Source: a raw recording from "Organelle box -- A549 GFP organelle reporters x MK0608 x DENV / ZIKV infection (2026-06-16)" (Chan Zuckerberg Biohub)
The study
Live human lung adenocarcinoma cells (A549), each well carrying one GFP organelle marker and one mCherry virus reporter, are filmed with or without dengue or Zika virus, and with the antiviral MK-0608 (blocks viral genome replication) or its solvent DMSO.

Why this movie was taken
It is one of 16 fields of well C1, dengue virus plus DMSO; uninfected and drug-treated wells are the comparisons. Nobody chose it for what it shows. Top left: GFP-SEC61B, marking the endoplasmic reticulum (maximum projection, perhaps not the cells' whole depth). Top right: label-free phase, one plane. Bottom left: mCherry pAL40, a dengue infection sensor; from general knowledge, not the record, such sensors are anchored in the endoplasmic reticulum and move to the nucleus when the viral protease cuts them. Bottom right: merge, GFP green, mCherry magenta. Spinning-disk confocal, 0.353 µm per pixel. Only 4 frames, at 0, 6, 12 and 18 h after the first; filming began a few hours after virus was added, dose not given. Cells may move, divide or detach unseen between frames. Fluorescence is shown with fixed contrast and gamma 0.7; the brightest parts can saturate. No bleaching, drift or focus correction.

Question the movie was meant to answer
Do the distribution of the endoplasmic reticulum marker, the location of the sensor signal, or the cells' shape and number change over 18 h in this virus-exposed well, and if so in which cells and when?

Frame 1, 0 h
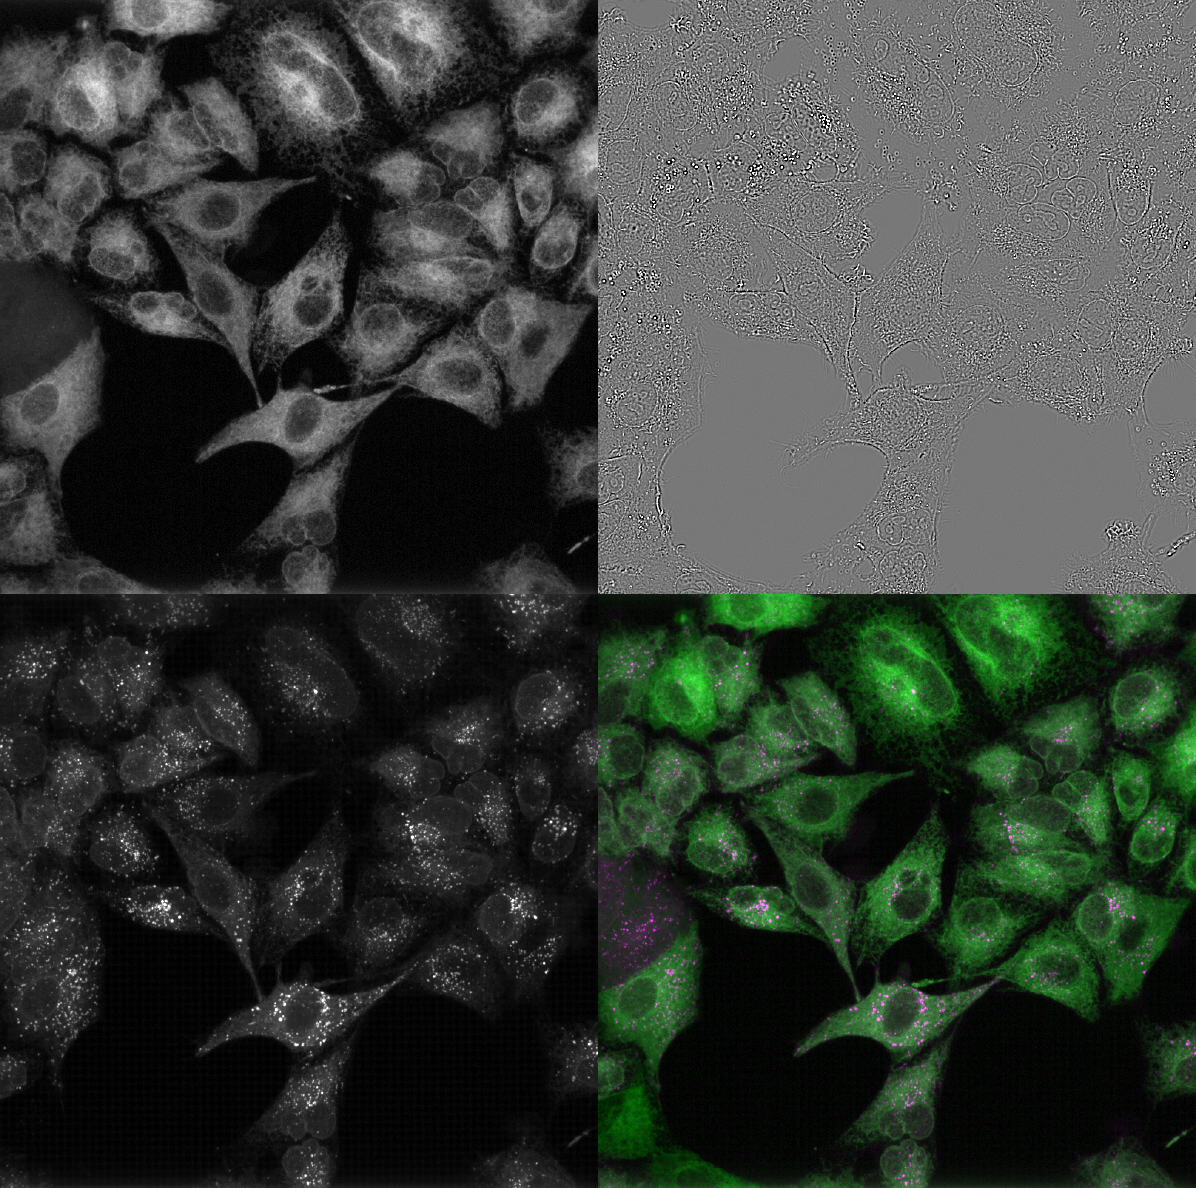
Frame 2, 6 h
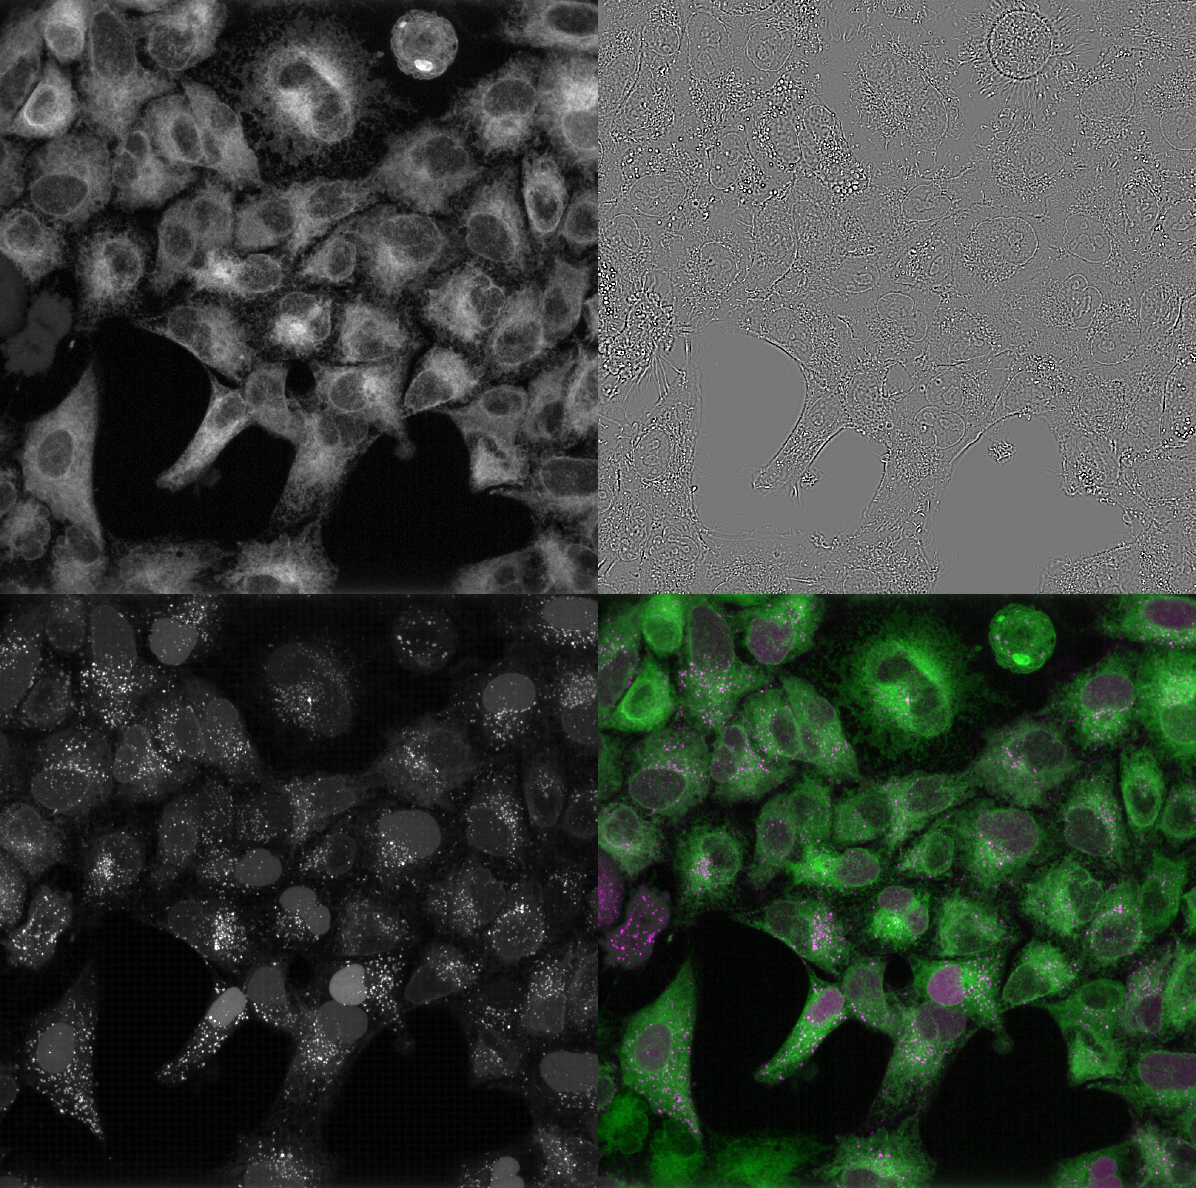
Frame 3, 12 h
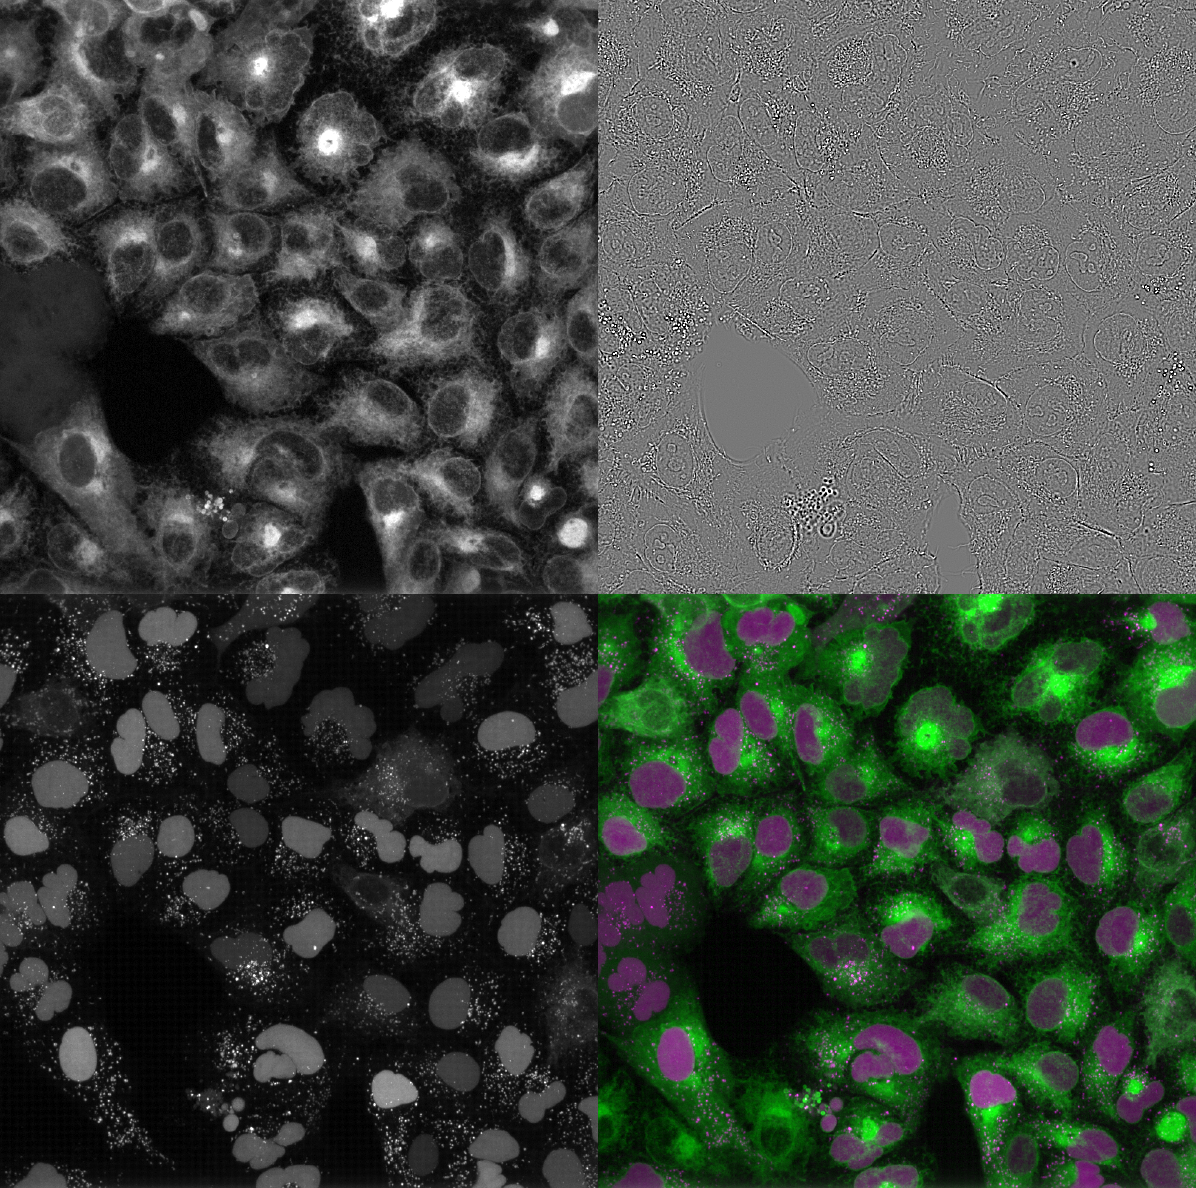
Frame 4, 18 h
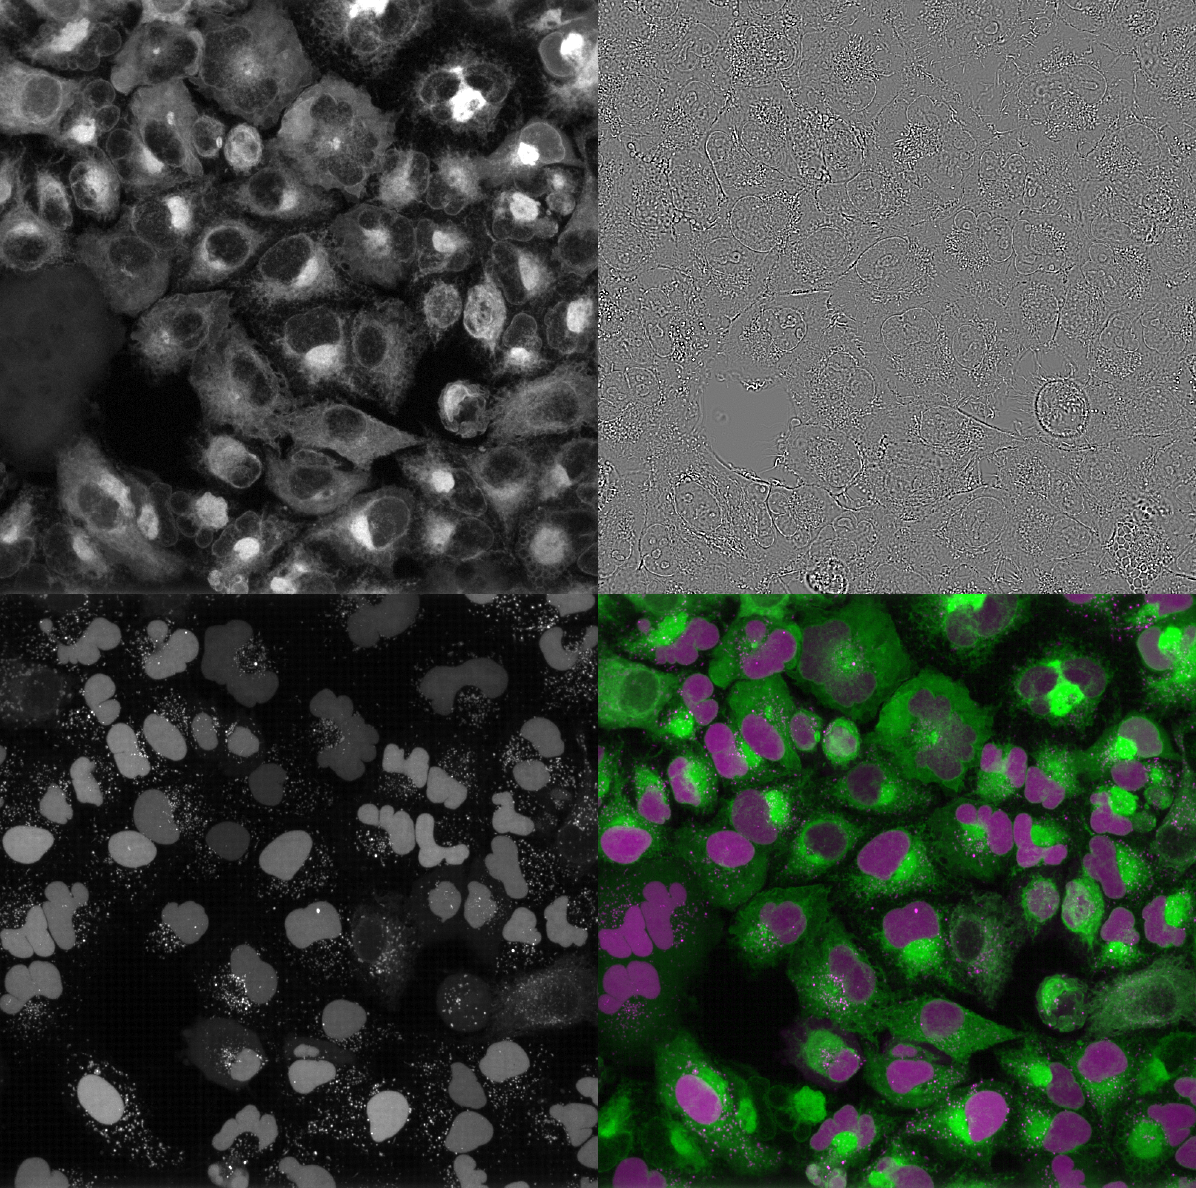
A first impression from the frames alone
A giant cell probably rounds up, then re-spreads as one cell with several nuclear lobes around the brightest ER mass. Seen: a very large spread cell at 0 h; near the same site a rounded cell with SEC61B clumps and retraction fibres at 6 h; a single large cell with two or three weakly filled nuclear lobes around a radiating ER patch at 12 h; and the same arrangement with an almost saturated star-shaped ER mass at 18 h. No obvious second daughter cell lies beside it. Inference: the cell may have left mitosis without dividing (slippage or failed cytokinesis), giving a multinucleate or lobed cell. This would be an alternative to the idea that the ER mass bends the nucleus: the lobes could come first and the ER would fill the space between them. Lineage is inferred across 6 h gaps, and A549 cells can do this without virus.

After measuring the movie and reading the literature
Rounded giant cell most likely divided into two
A very large dengue-exposed cell that rounded up at 6 h was probably just dividing: by 12 h two look-alike cells flank its position, one cut off by the top edge of the picture, so there is no good evidence that division failed.

What decides the claim, lineage between 6 h frames and a chromosome marker, cannot be tested in this movie. This is one cell in one field.

The first reader saw a giant cell round up and re-spread as one lobed cell, and suggested failed division. The rounding is real: a giant cell at the top edge at 0 h, a 25 µm sphere with retraction fibres and SEC61B clumps at 6 h, sensor still outside the nucleus. At 12 and 18 h a large cell with a lobed, dim nucleus wraps a bright ER mass nearby.

The count of daughters fails. At 12 h a second, similar cell, cut by the top edge, stands on the other side of the site; that strip was almost empty at 6 h. Among 47 nuclei these two form the only close pair centred on the rounded cell, with equal sensor level. A random point has such a matched pair 3-7% of the time. The left giant also has exactly one such pair, with sensor 9% apart.

Several measurements weaken this. Any pair flanks 21-36% of random points. Eleven of 47 nuclei are dim and 24% of dim pairs match within 5%. The left pair differs by about 20% at 18 h. Spot samples of cytoplasmic GFP did not match within either pair. Central ER exclusion is weaker than in four other rounded cells, though that measure also missed a visible case. The pairing was noticed by eye before it was tested.

In five other movies, 4 of 6 hand-picked mitosis-like events leave cells compatible with two daughters, all in uninfected or drug-treated wells; the one ambiguous and one unassignable event are in the untreated dengue well. That is too few to compare infected with uninfected.

Maximum projection could merge overlapping lobes or hide gaps between nuclei, gamma and saturation exaggerate the ER mass, and the field edge hides most of the second cell, which probably explains the single-cell reading. Six-hour sampling could turn a division or a cell exchange into an apparent re-spreading.

Lobed nuclei occur at 0 h and under MK-0608 without bright ER masses, so a mass is not required for lobes; which came first here is untested, as is any viral cause.

The nearest paper opened is PMC5303270, on centriole and spindle defects in Zika- and dengue-infected HeLa. Giant A549 cells and perinuclear ER gathering are also in print. Nothing new is established. Ordinary division is most likely (about 72%), failed division about 13%; denser imaging with a chromosome marker would settle it.

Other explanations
1. Slippage or failed cytokinesis giving one multinucleate or lobed cell, with A1 an immigrant: about 13%. For: large lobed nucleus; the ambiguous two-lobed C1_5 cell at a rounded cell's site. Against: the matched cell A1 on the other side, absent at 6 h; lobes mostly connected.
2. Rounded cell detached or died and neighbours moved in: about 9%. For: 6 h gap, weak central ER exclusion. Against: intact retraction fibres, a pair of dim cells around the site.
3. Multipolar or otherwise abnormal mitosis that still gave two lobed daughters: about 6%; untestable without a chromosome marker.
Lobes first or ER mass first: not ordered here. Lobed nuclei exist at 0 h in this field before bright ER masses and in D1_4, infected plus MK-0608, without such masses. So an ER mass is not required for lobes in those cells; it may still deepen them.

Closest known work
Nearest: PMC5303270 (opened, passages): Zika, and in HeLa also dengue-2, give supernumerary centriolar foci and spindle positioning defects, with multipolar spindles described for Zika. Same virus family and subject; differs in fixed cells, other lines, and no failed-division lineage. 
PMC5180086 (opened, passages): live imaging, more abnormal mitoses in Zika-infected neural progenitors; different virus and cell.
PMC6199859 (opened, passages): A549 cells become giant and polynucleate under staurosporine and resume dividing after removal; no virus, and polynucleate cells were reported in treated, not untreated, cultures.
PMC10754076 (opened, passages): flavivirus gathers ER clusters into large perinuclear compartments, like the bright ER mass; no mitosis in the passages read.
PMC9640912 (opened, passages): ER-anchored, protease-released dengue reporter with nuclear signal from about 8 h; same sensor logic.
Left as new after these: nothing established.

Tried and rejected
GFP and phase cross-correlation for drift gave inconsistent large shifts. A first nuclear threshold missed dim nuclei including both A cells at 12 h and was lowered. Radial ER profile as a mitosis test: failed on one visible case, so not relied on. Cytoplasmic GFP point samples did not pair the cells: B1 0.167 against B2 0.374 and 0.187; A1 0.011 against A2 0.095 and 0.100; the positions were uneven, but as measured they speak against the pairing. Lobed-nucleus counts per well were not done: touching nuclei spoil solidity and uninfected nuclei have no sensor fill. Nuclear area percentiles are contaminated by merged nuclei and not used as evidence.

